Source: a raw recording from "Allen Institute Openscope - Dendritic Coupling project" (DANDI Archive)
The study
Mice were habituated to Gabor-patch sequences and natural movies, whose patterns were violated in later sessions. Two depths of visual cortex were imaged at once to compare apical dendrites with cell bodies below.

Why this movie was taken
It is one of many recordings in the collection, an excerpt not chosen for its content, so it may be uneventful. Awake head-fixed female mouse 698808 (Rbp4-Cre;Camk2a-tTA;Ai93, 92 days old), free to run on a wheel; lateromedial visual area. Two-photon GCaMP6f in layer 5 pyramidal neurons; brightening reports calcium rises with activity. Left panel: nominal depth 20 um, aimed at apical dendrites. Right: 330 um, aimed at cell bodies. A bright cell can ghost at the same spot in the other panel (crosstalk). Blank screen 0 to 9.8 s, then regular Gabor sequences without violations (four 0.3 s images, 0.3 s blank, repeating every 1.5 s) to 50.1 s. Recorded running speed is 0 cm/s throughout. 160 frames, each averaging 3 raw frames taken at 9.5 Hz (about 0.3 s per frame), so fast events are blurred. Motion-corrected and denoised by the authors; fixed contrast, set separately per panel, so brightness cannot be compared between panels. Scale not recorded; the picture may be rotated or mirrored.

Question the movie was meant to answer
Does activity in either plane change between blank screen and Gabor sequences, and do dendrites and cell bodies vary together?

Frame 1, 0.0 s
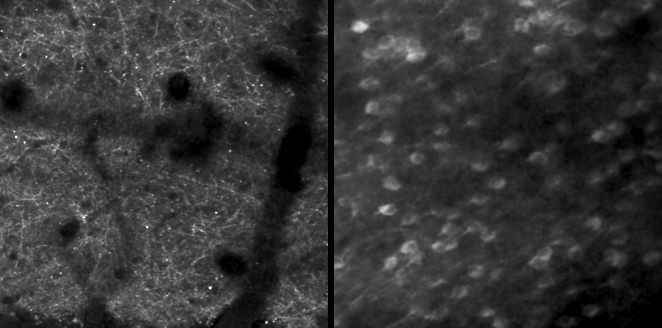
Layer 5 pyramidal neurons in a lateromedial visual area are at rest in front of a blank screen, in a stationary mouse. Each neuron has a cell body in the deep plane and an apical dendrite that climbs to branch as a tuft near the surface. From other work, basal and perisomatic dendrites receive much of the feedforward drive, while tufts receive much of the feedback from higher areas. Back-propagating spikes and dendritic calcium spikes can couple the two compartments, and GCaMP6f reports the resulting calcium.

The superficial plane holds a dense mesh of fine processes and bright points, probably tuft branches with spines, cut-across dendrites and some axonal boutons. Blood vessels carry no indicator, so they leave dark gaps and shadows. In the deep plane many somata show rings around darker centres, as expected when GCaMP stays out of the nucleus, which suggests mostly healthy cells. Oblique streaks between them are probably dendrites.

A few somata are much brighter than their neighbours, but one frame cannot separate firing from higher expression or resting calcium. This blank period sets the baseline for asking whether Gabors recruit either compartment. Without traced branches, the two planes can be compared only as populations.

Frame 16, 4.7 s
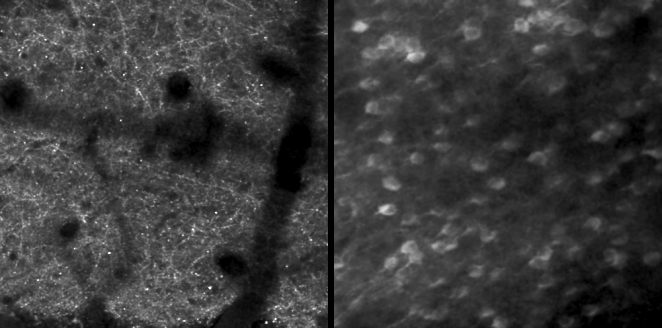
Without a visual stimulus, ongoing activity takes two forms: a shared rise through the mesh of fine processes, and brief events in a few cells. Mesh calcium climbs in both planes at 1.6 to 1.9 s, falls back, and climbs again from 3.8 to 4.7 s, while vessel lumens stay dark. The mesh pools axons and dendrites of many neurons, so this probably reflects shared input or scattered firing across the population. In layer 2/3 of V1, such neuropil fluctuations are coherent over at least 200 µm (PMC5519560).

On top of this, a patch of tuft processes and puncta beside the large vessel gains calcium weakly near 2 s and more strongly from 3.8 s. Spontaneous synaptic input, local dendritic events or back-propagating spikes could each do this; without traced branches, they cannot be told apart.

Among the somata, one near the vessel-side group brightens around 3.8 s and then eases back, while a bright cell in the field corner is dimmer after the first second, probably as calcium from earlier firing is cleared. The persistently brightest soma below it barely changes, which favours high expression or resting calcium over a burst. Most somata hold their baseline, so the shared rise is carried by the processes, not by a visible step in cell bodies.

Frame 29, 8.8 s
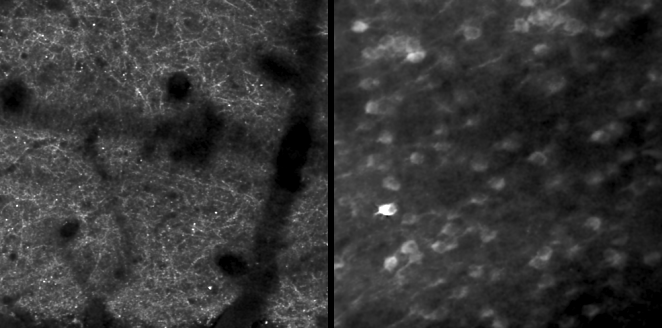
Spontaneous activity now includes two distinct events, both before any Gabor appears. Tuft calcium starts to rise near 6.0 s and peaks at 6.6 s, when a long, thin dendrite lights up along much of its visible length and a branched stretch and puncta across the pial vessel shadow brighten too. Calcium along a whole branch suggests a regenerative dendritic event or back-propagating spikes rather than input to one spine. One frame later, at 6.9 s, two widely separated somata jump from baseline, one in the cluster near the field edge, while the tufts are already fading; all have largely dimmed by 7.6 s. These somata do not lead the tuft event, so other cells probably own those branches, or shared input reached the two compartments in turn.

A burst sequence in neighbouring somata follows. The soma below the persistently bright one flashes at 7.9 s and partly clears by 8.5 s. The persistently bright soma is near baseline at 8.2 s, rises at 8.5 s and surges at 8.8 s with its proximal processes, probably from a spike burst, so it is excitable and not merely a strong expressor. The lower soma is rising again by then. The tuft plane shows no comparable rise; these cells' tufts may be silent or out of view.

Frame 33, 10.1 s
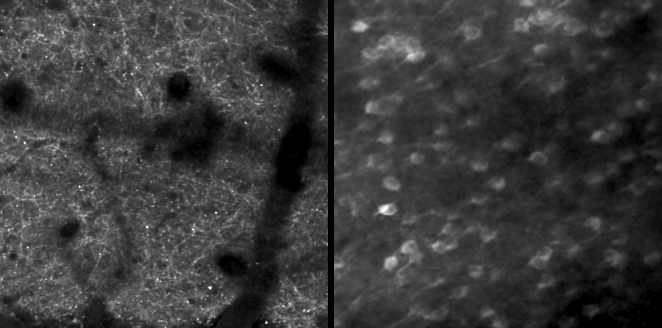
The Gabors begin at about 9.8 s, and calcium rises almost at once through the mesh of fine processes in both planes. The mesh is at a low point at 9.5 s; by 10.1 s it has climbed in both planes as high as its strongest spontaneous rises on the blank screen. Vessel lumens hardly change, so screen light leaking into the detectors is unlikely. The timing suggests a visually driven increase in pooled axonal and dendritic calcium. Still, rises almost this large came without a stimulus, so one onset cannot exclude chance or arousal. The identifiable somata show no matching step, and neuropil can respond more reliably than nearby cell bodies, as reported for layer 2/3 of V1 (PMC5519560).

Just before this, two neighbouring somata fire in turn. As the soma that surged at 8.8 s begins to dim, the one below it jumps at 9.1 s together with the base of a process, probably from its own spike burst. It falls most of the way back by 10.1 s, while the first stays somewhat bright. The short lag could reflect shared input or chance; one pair is no evidence of a connection.

A few puncta beyond the large vessel also brighten at 9.1 s and fade by 10.1 s; they could be boutons, spines or cut branches of any cell.

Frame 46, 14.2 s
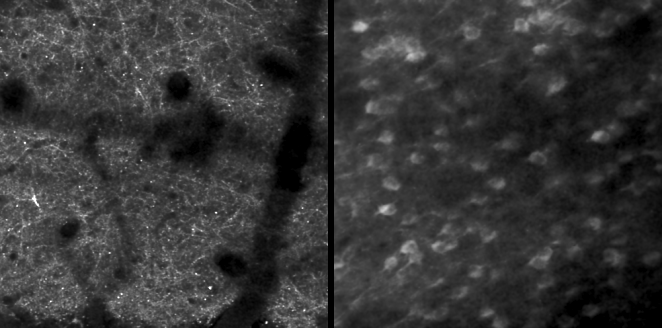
The calcium rise that followed Gabor onset proves brief: the mesh in both planes peaks at 10.4 s, stays raised to about 11.3 s and is near its earlier level by 11.7 s. The sequences starting at 11.3 and 12.8 s bring no second rise, so the response, if visual, fades or adapts within one sequence, or the first rise reflected a change of state at screen onset.

Identified layer 5 somata meanwhile fire in turn. One soma at the sparse side of the field surges from 10.4 to 10.7 s and is nearly back by 11.3 s, when two others, far apart, are bright together before fading by 12.0 s. Such brief transients suggest short spike bursts. The persistently bright cell declines slowly, flares again at 12.3 to 12.6 s and is near baseline by 13.6 s, so it fires a second burst rather than simply winding down. Smaller rises follow at 13.6 s in a few more somata.

In the tuft plane, one small branched process lights up at 12.6 s, dims by 13.6 s and returns more strongly at 14.2 s. Its connected branches share the signal, favouring a local dendritic event or back-propagating spikes over input to one spine. No soma shows matching pulses, so its parent may be out of view. The two pulses are roughly one sequence apart, but two are too few to establish stimulus locking.

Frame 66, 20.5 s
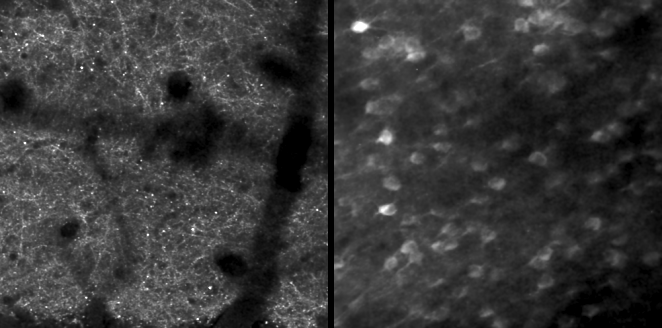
Layer 5 activity is carried by a few cells, and at 16.7 s one soma and one tuft branch fire together. A branched tuft process near the field margin lights up abruptly at 16.7 s, stays bright at 17.0 s and is nearly dark by 17.3 s. A soma at the field edge jumps in the same frame, peaks at 17.0 s and clears by about 17.6 s. A burst that back-propagates, or a dendritic spike that drives one, would produce this match; a single coincidence between untraced structures cannot show that they belong to one neuron. The small branched process active at 14.2 s is quiet by 15.4 s, and a soma that was raised then has dimmed.

After a brief flash in an isolated soma at 18.6 s, a new cluster of events begins. In the tufts, a beaded line and a bright spot appear at 18.9 s and have mostly faded by 20.5 s, suggesting calcium along one axon's boutons or a spiny branch. The bright corner soma surges only at 19.2 s, eases near 19.9 s and is high again at 20.5 s, so it probably fires repeatedly and did not lead the beaded event. A distant soma brightens at 19.5 s, while two others nearer the corner cell are raised at 20.5 s. Most somata stay steady, and no rise repeats with the roughly seven sequences shown so far.

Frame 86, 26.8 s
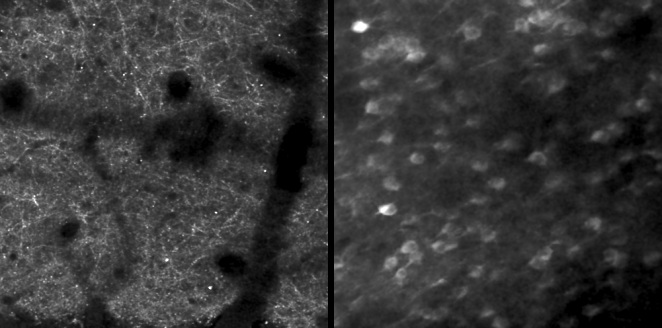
Layer 5 activity now combines sustained firing in one neuron with short bursts in a few others. The corner soma stays raised for more than 6 s with two crests, near 22.5 and 25 s, and a partial dip near 24.3 s. GCaMP6f usually clears in about a second after brief firing, so this cell probably keeps spiking across several Gabor sequences, with its rate rising and falling.

Two neighbours along the same side burst more briefly. The soma raised at 20.5 s peaks at 20.8 s, falls, and flares again at 22.4 s, when the persistently bright soma also surges. Another cell flashes at 23.0 s, and one at the opposite end of the field at 23.6 s. At 25.8 s the persistently bright soma surges again, a distant soma rises, and a short process flashes. The latter two have largely subsided by 26.8 s, while the bright soma clears more slowly. Shared input is possible, but so is chance.

In the tuft plane, an elongated beaded stretch lights up at 25.5 to 25.8 s with these somata and is dark again by 26.5 s. A separate branched process beside it, the one that pulsed at 12.6 and 14.2 s, brightens on its own at 26.8 s. Adjacent tuft processes therefore follow different timing, as expected if they belong to different neurons. Most cells still show no repeating response to the sequences.

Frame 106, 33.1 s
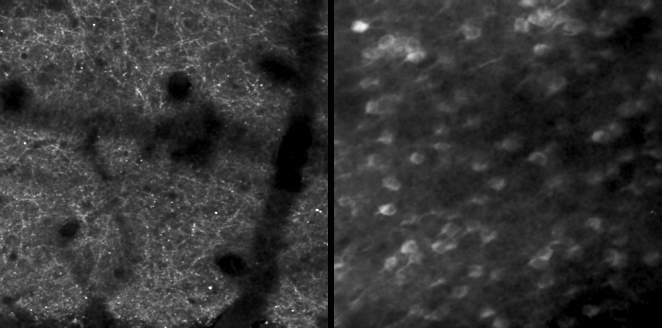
The two compartments share another moment of activity. At 28.7 to 29.0 s at least four widely spaced somata brighten together, while in the tuft plane a long thin dendrite, short branches at the opposite edge and puncta near a round vessel gain a modest amount of calcium. Most of this has subsided by 29.9 s, with one soma still slightly raised, as expected after brief spike bursts. Shared input recruiting a small ensemble, with spikes back-propagating into some tufts, would fit. A stronger tuft event occurred without Gabors at 6.6 s, so internally generated activity is as plausible as a visual response.

Other cells keep their own timing. A soma in the lower cluster starts to rise at 27.4 s, peaks at 28.4 s and stays raised past 30 s, and one at the far edge flashes at 31.2 s. The corner soma eases close to baseline by about 29.9 s, then surges again at 31.5 s and decays, so its firing probably comes in bouts. The tuft branch bright at 26.8 s is quiet by 27.7 s. By 33.1 s most of both planes is near or below its earlier level, with the mesh at its dimmest near 32.5 s, and no regular population response follows the sequences.

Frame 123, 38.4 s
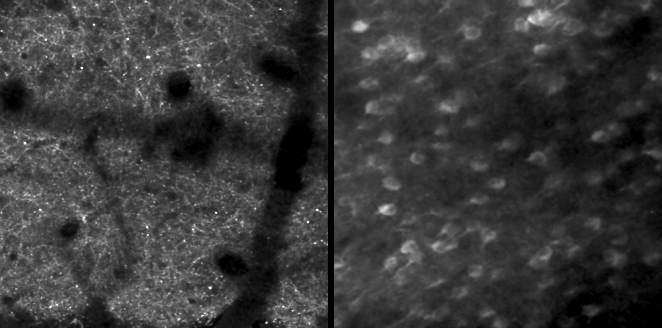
A small ensemble of layer 5 neurons fires in close succession, with no branch-wide event in the tufts. After a quiet stretch, broken by one soma's flash at 34.4 s as the corner soma returns to baseline, a soma in the lower cluster starts to rise near 35.0 s and flares at 35.6 to 35.9 s. At least three others brighten between 35.6 and 36.2 s, and most are near baseline by 36.6 s, suggesting short spike bursts. The flare comes within the first 0.6 s of a Gabor sequence, whereas the ensemble near 29 s fired about a second into one, so fixed stimulus locking gains no support. One participant flares again at 38.4 s, somewhat more weakly, as does a cell in the cluster at the far side.

In the tuft plane, a few spots flash at 36.2 s, and the mesh and many puncta brighten at 37.5 s and again at 38.4 s, when the deep mesh rises too. At 38.4 s about a third of the superficial plane gains signal and almost none loses it. A shift in depth should make some processes fade as others appear, so widespread axonal and dendritic activity is the better reading. It resembles the mesh rises seen on the blank screen and at Gabor onset.

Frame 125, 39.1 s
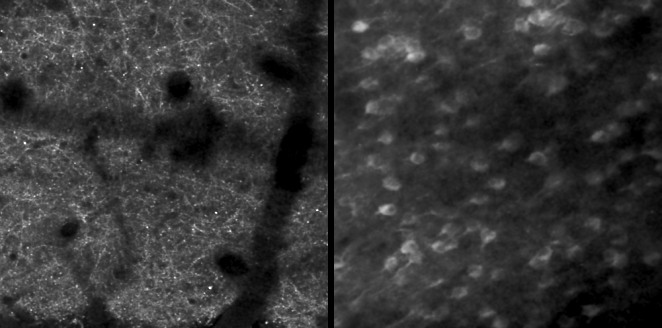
The brief activity seen at 38.4 s ends, and calcium clears over about 0.7 s in both planes. The soma that had brightened a second time is visibly dimmer by 38.8 s and close to its neighbours' level by 39.1 s. The cell in the distant cluster also fades, and a cell at the far edge peaks at 38.8 s and is dimmer at 39.1 s. This stepwise decline is fast enough for GCaMP6f after a short spike burst. The corner soma and most others hold steady.

In the tuft plane, many bright puncta and the surrounding mesh fade over the same interval, including a small branched spot beside a vessel that is still bright at 38.8 s. The superficial and deep mesh fall together, as they rose together, which points to activity shared across the population rather than coupling between any one tuft and its cell body.

By the stated timing a Gabor sequence starts near 38.3 s. The mesh peak falls in its first image and the decline in the next ones. A quick response to the sequence could do this, but most earlier sequences brought no such peak, and spontaneous rises looked alike.

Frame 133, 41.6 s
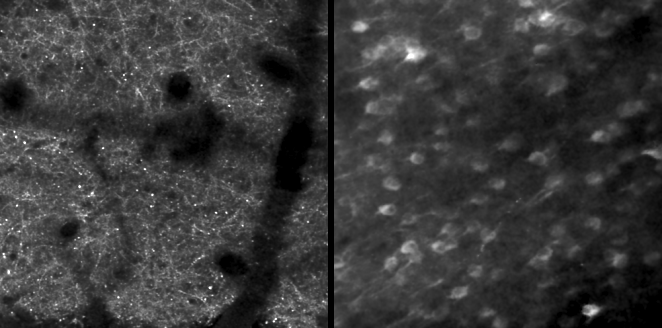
Layer 5 neurons fire in a relay of short bursts while tuft activity builds. One previously quiet, isolated soma starts to rise at 39.4 s, peaks near 40.0 s and is close to baseline by 41.3 s, a fast rise and slower clearance that suggest a brief spike burst. As it fades, another soma brightens with its attached process, peaking at 40.7 s, so calcium reaches its proximal dendrite too. At 41.3 s two widely separated somata surge, followed at 41.6 s by one in another cluster. The first rise precedes the sequence expected near 39.8 s, and the others are scattered in time, so stimulus locking again gains no support.

In the tuft plane, a short branched process flashes at 40.3 to 40.7 s and another, far away, at 40.7 to 41.0 s, probably local dendritic calcium or back-propagating spikes in untraced cells. Many puncta brighten with them, and the number stays high through 41.6 s. Almost no process dims as these appear, so synaptic, axonal or spine calcium is more likely than tissue shifting in depth. The tufts and the cell bodies thus become busier over the same two seconds, though without pairing of single cells.

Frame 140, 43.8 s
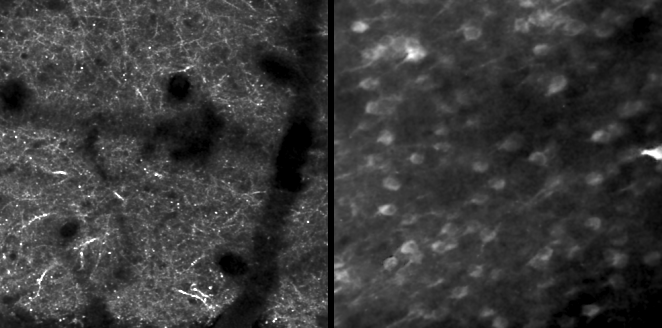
The tufts produce their most widespread event so far. Calcium is low at 43.2 s, then at 43.5 s many separate dendritic stretches and forked branches rise together, mostly on one side of the pial vessel shadow, and they are brighter still at 43.8 s. Shared onset along whole branches favours regenerative dendritic spikes or back-propagating spikes, in one broad tuft or several.

In the deep plane, an edge soma and its process, already raised by bursts at 41.9 and 42.5 s, rise again at 43.5 s and surge at 43.8 s. This is the soma that flashed at 16.7 s, when one of the branches now lit also flashed. A repeated match makes it a plausible parent for that branch, but it is still untraced, and at 0.3 s sampling the order cannot show which compartment led. Its bursts before 43 s brought only faint tuft signals, so if it is the parent, only some bursts spread strongly into the tuft. A cell at the opposite edge brightens more modestly.

Earlier, two other somata surged at 41.9 s, stayed bright at 42.2 s and largely faded by 42.9 s. The clustered soma that brightened at 41.6 s burst again at 42.5 to 42.9 s and declined gradually. Only a short tuft stretch flashed near them, at 41.9 to 42.2 s. Cell body firing and visible tuft calcium thus coincide only sometimes.

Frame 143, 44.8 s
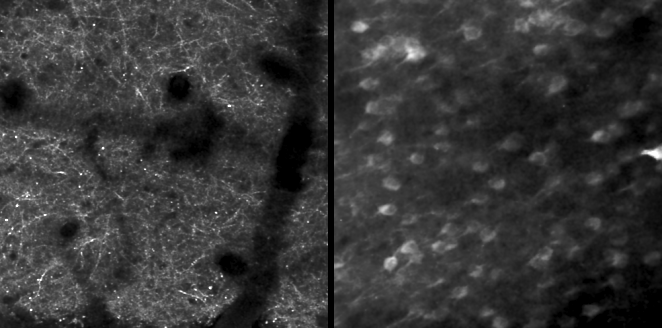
The tuft event spreads to a second group of dendrites before calcium clears. At 44.1 s processes across the vessel shadow brighten, including one beside a round vessel that was already rising at 43.8 s, while the first group stays high. Several branches of the first group dip slightly at 44.1 s and recover at 44.4 s, which suggests a second spike or burst rather than one decaying transient. By 44.8 s most of both groups has faded, leaving weak traces in a few branches. Staggered onsets suggest more than one tuft, or separate events within one, rather than a single synchronous spike.

Among the somata, one in the column nearest the vessel-side edge flashes at 44.1 s, matching the second group's peak, and falls by 44.4 s, probably a short burst. Another, in the cluster near the corner, is raised at 44.1 to 44.4 s and eases by 44.8 s. The edge soma that surged with the first group stays bright at 44.8 s, after the tufts have dimmed. If it is the parent cell, its soma clears calcium more slowly than its tuft or goes on firing without it; slower somatic than dendritic signals are typical of layer 5 neurons in V1 (PMC6974354). A lower-cluster soma begins to rise at 44.8 s without clear new tuft activity.

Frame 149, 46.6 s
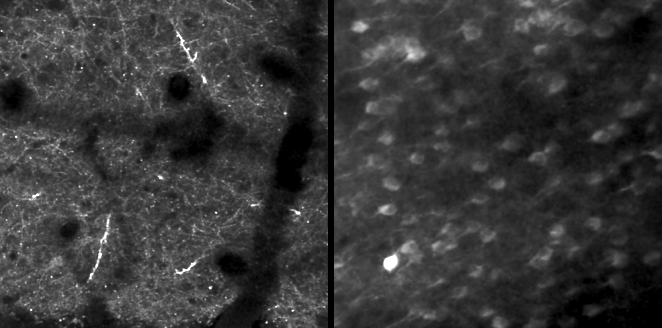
Two more tuft events follow while one soma is already firing hard. The lower-cluster soma starts to rise at 44.8 s, surges by 45.1 s with a process at its base and stays bright throughout, probably through continued spiking. At 45.4 to 45.7 s a long, forked, beaded tuft process and several shorter stretches light up, then go dark by 46.0 s. In the same two frames a process near the edge soma flashes in the deep plane, so one cell's shaft and tuft may be firing together, though neither is traced.

At 46.3 s different dendritic stretches, on both sides of the pial vessel shadow, light up together, and they are brighter still at 46.6 s. Their thick, knobbly outlines suggest spiny dendrites rather than axons, and their shared onset favours a regenerative or back-propagated event in one broad tuft, or in several tufts driven together.

The lower-cluster soma leads the first of these events by about 0.3 s and the second by over 1 s. If it is the parent of the second group, its tuft joined only late in the burst; an unseen parent is equally possible, and this soma's earlier bursts brought no calcium into those stretches. A modest somatic rise elsewhere appears at 46.6 s, with the tuft peak. The edge soma clears over more than 1 s.

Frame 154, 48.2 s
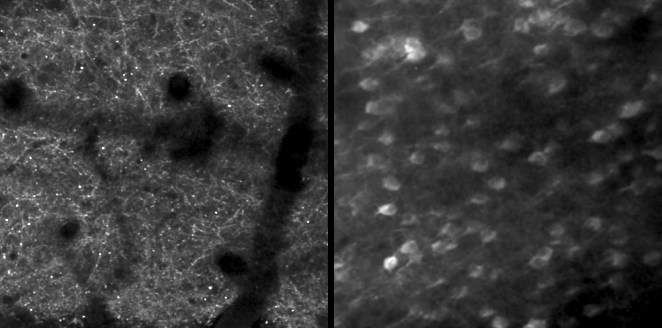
The tuft event ends almost at once across all its branches, while the bursting lower-cluster soma winds down more slowly. The lit dendritic stretches on both sides of the vessel shadow drop to about half by 47.0 s and most are near baseline by 47.3 s. Their shared onset and shared decline strengthen the case for one event, in one tuft or in several driven together. The soma stays high to 47.3 s, then fades stepwise and still holds about half of its displayed rise at 48.2 s. Layer 5 dendrites in V1 show faster calcium signals than their somata (PMC6974354), but continued somatic spiking or an unrelated parent could also produce the lag, and parentage remains untraced.

Other layer 5 neurons then take turns. The soma that rose with the tufts peaks near 47.0 s, an edge soma brightens from 47.3 to 47.6 s and its neighbour by 47.9 s, and two distant somata rise at 48.2 s. The mesh in the deep plane and scattered tuft puncta also brighten at 47.9 to 48.2 s. A sequence begins near 47.3 s, but these staggered onsets, without new branch-wide tuft activity, give no clear Gabor response.

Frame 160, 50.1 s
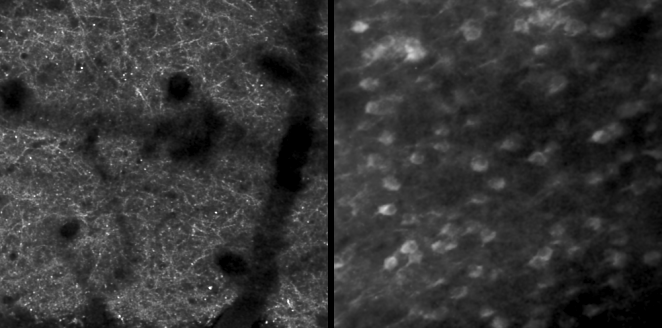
Layer 5 neurons end the recording with brief bursts passing between cells rather than the population firing together. The two distant somata raised at 48.2 s fade by about 48.8 s, when a soma next to one of them peaks; it had begun rising at 48.5 s, before the sequence expected near 48.8 s. The lower-cluster soma clears gradually while its neighbour rises modestly and eases. A ring-shaped soma, quiet until then, jumps at 49.8 s and is already dimmer at 50.1 s, suggesting a short spike burst.

In the tuft plane, a short process and a few bright spots near the vessel flash at 49.2 to 49.5 s, and another small process beyond the vessel lights up at 50.1 s. These probably reflect local dendritic or axonal calcium.

Overall, the mesh of processes rose in both planes once, when Gabors first appeared, and later sequences brought no repeated response; cell bodies showed no step at onset. The strong tuft events came late in the Gabor period. The mesh of the two planes rises and falls together, but single tuft events and identified somata match only sometimes; averaging over repeated onsets and tracing would be needed to test either link.

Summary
Layer 5 pyramidal neurons spike at the soma and send apical dendrites to a superficial tuft. GCaMP6f reports calcium in both, and back-propagating or dendritic spikes can link them. Here activity had two scales: slow shared rises of the mesh of processes in both planes, and brief bursts passing between single cells. On the blank screen the mesh rose at 1.6 and 4.7 s, tuft branches lit at 6.6 s with two somata one frame later, and neighbouring somata surged in turn at 7.9 to 9.1 s. When Gabors began, the mesh jumped in both planes, peaked at 10.4 s and receded by 11.7 s. Then single somata fired briefly, a tuft branch and an edge soma flashed together at 16.7 s, and the corner soma stayed raised for over 6 s from 19.2 s. Small ensembles fired near 29.0 s, with modest tuft signals, and near 35.6 s, without. Mesh and puncta brightened widely at 38.4 s. The strongest tuft events ran from 43.5 to 44.8 s, at 45.4 s and from 46.3 to 47.0 s, with somata firing nearby in time.

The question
The movie answers partly. Mesh calcium rose in both planes within about 0.3 s of Gabor onset, the largest such jump in the clip, while identifiable somata showed no step. It came once: later sequences brought no average rise. Similar but smaller rises on the blank mean a single onset cannot separate vision from arousal; two of three other Gabor clips, from other mice, show a joint jump, and one of this mouse running does not. More somata and tufts were active late in the Gabor period, but a 9.8 s blank is too short to credit the stimulus. The compartments do vary together as populations: mesh in the two planes correlates at about 0.8 with no lag, and tuft activity tracks the number of active somata (about 0.6, or 0.46 before 40 s). Neither plane's fine structure appears in the other's mesh signal, so crosstalk is an unlikely cause. Single events match only sometimes: the tuft process at 12.6 and 14.2 s and the ensemble near 35.6 s lacked a clear partner. In traced V1 neurons, nearly all distal events appear nearer the soma, while about 40% of somatic ones fade before the tuft (PMC6974354). Here branches were not traced, so coupling within neurons remains untested.

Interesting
1. One tuft branch and one edge soma fired together at 16.7 s and again from 43.5 s, yet somatic bursts at 41.9 and 42.5 s brought only faint tuft calcium. This could be one neuron whose bursts reach the tuft only sometimes, or two cells sharing input. I am confident of the matched timing and moderately sure of a link. Tracing the branch to the soma would test it, and a longer recording would show how often bursts fail to spread.

2. Three tuft events used different sets of branches within about 4 s, in a stationary mouse. They could be separate neurons recruited by feedback or arousal, or separate events within fewer tufts. I am confident of the events, not their cause. Sparse labelling would separate the tufts; pupil recording would test arousal, and silencing feedback would test its role.

3. The mesh responded to the first Gabor sequence but not to later ones. This could be adaptation, a response to novelty or a passing change in arousal. I am sure of the rise but have low confidence that vision caused it. Averaging many blank-to-Gabor onsets, with pupil size recorded, would decide.

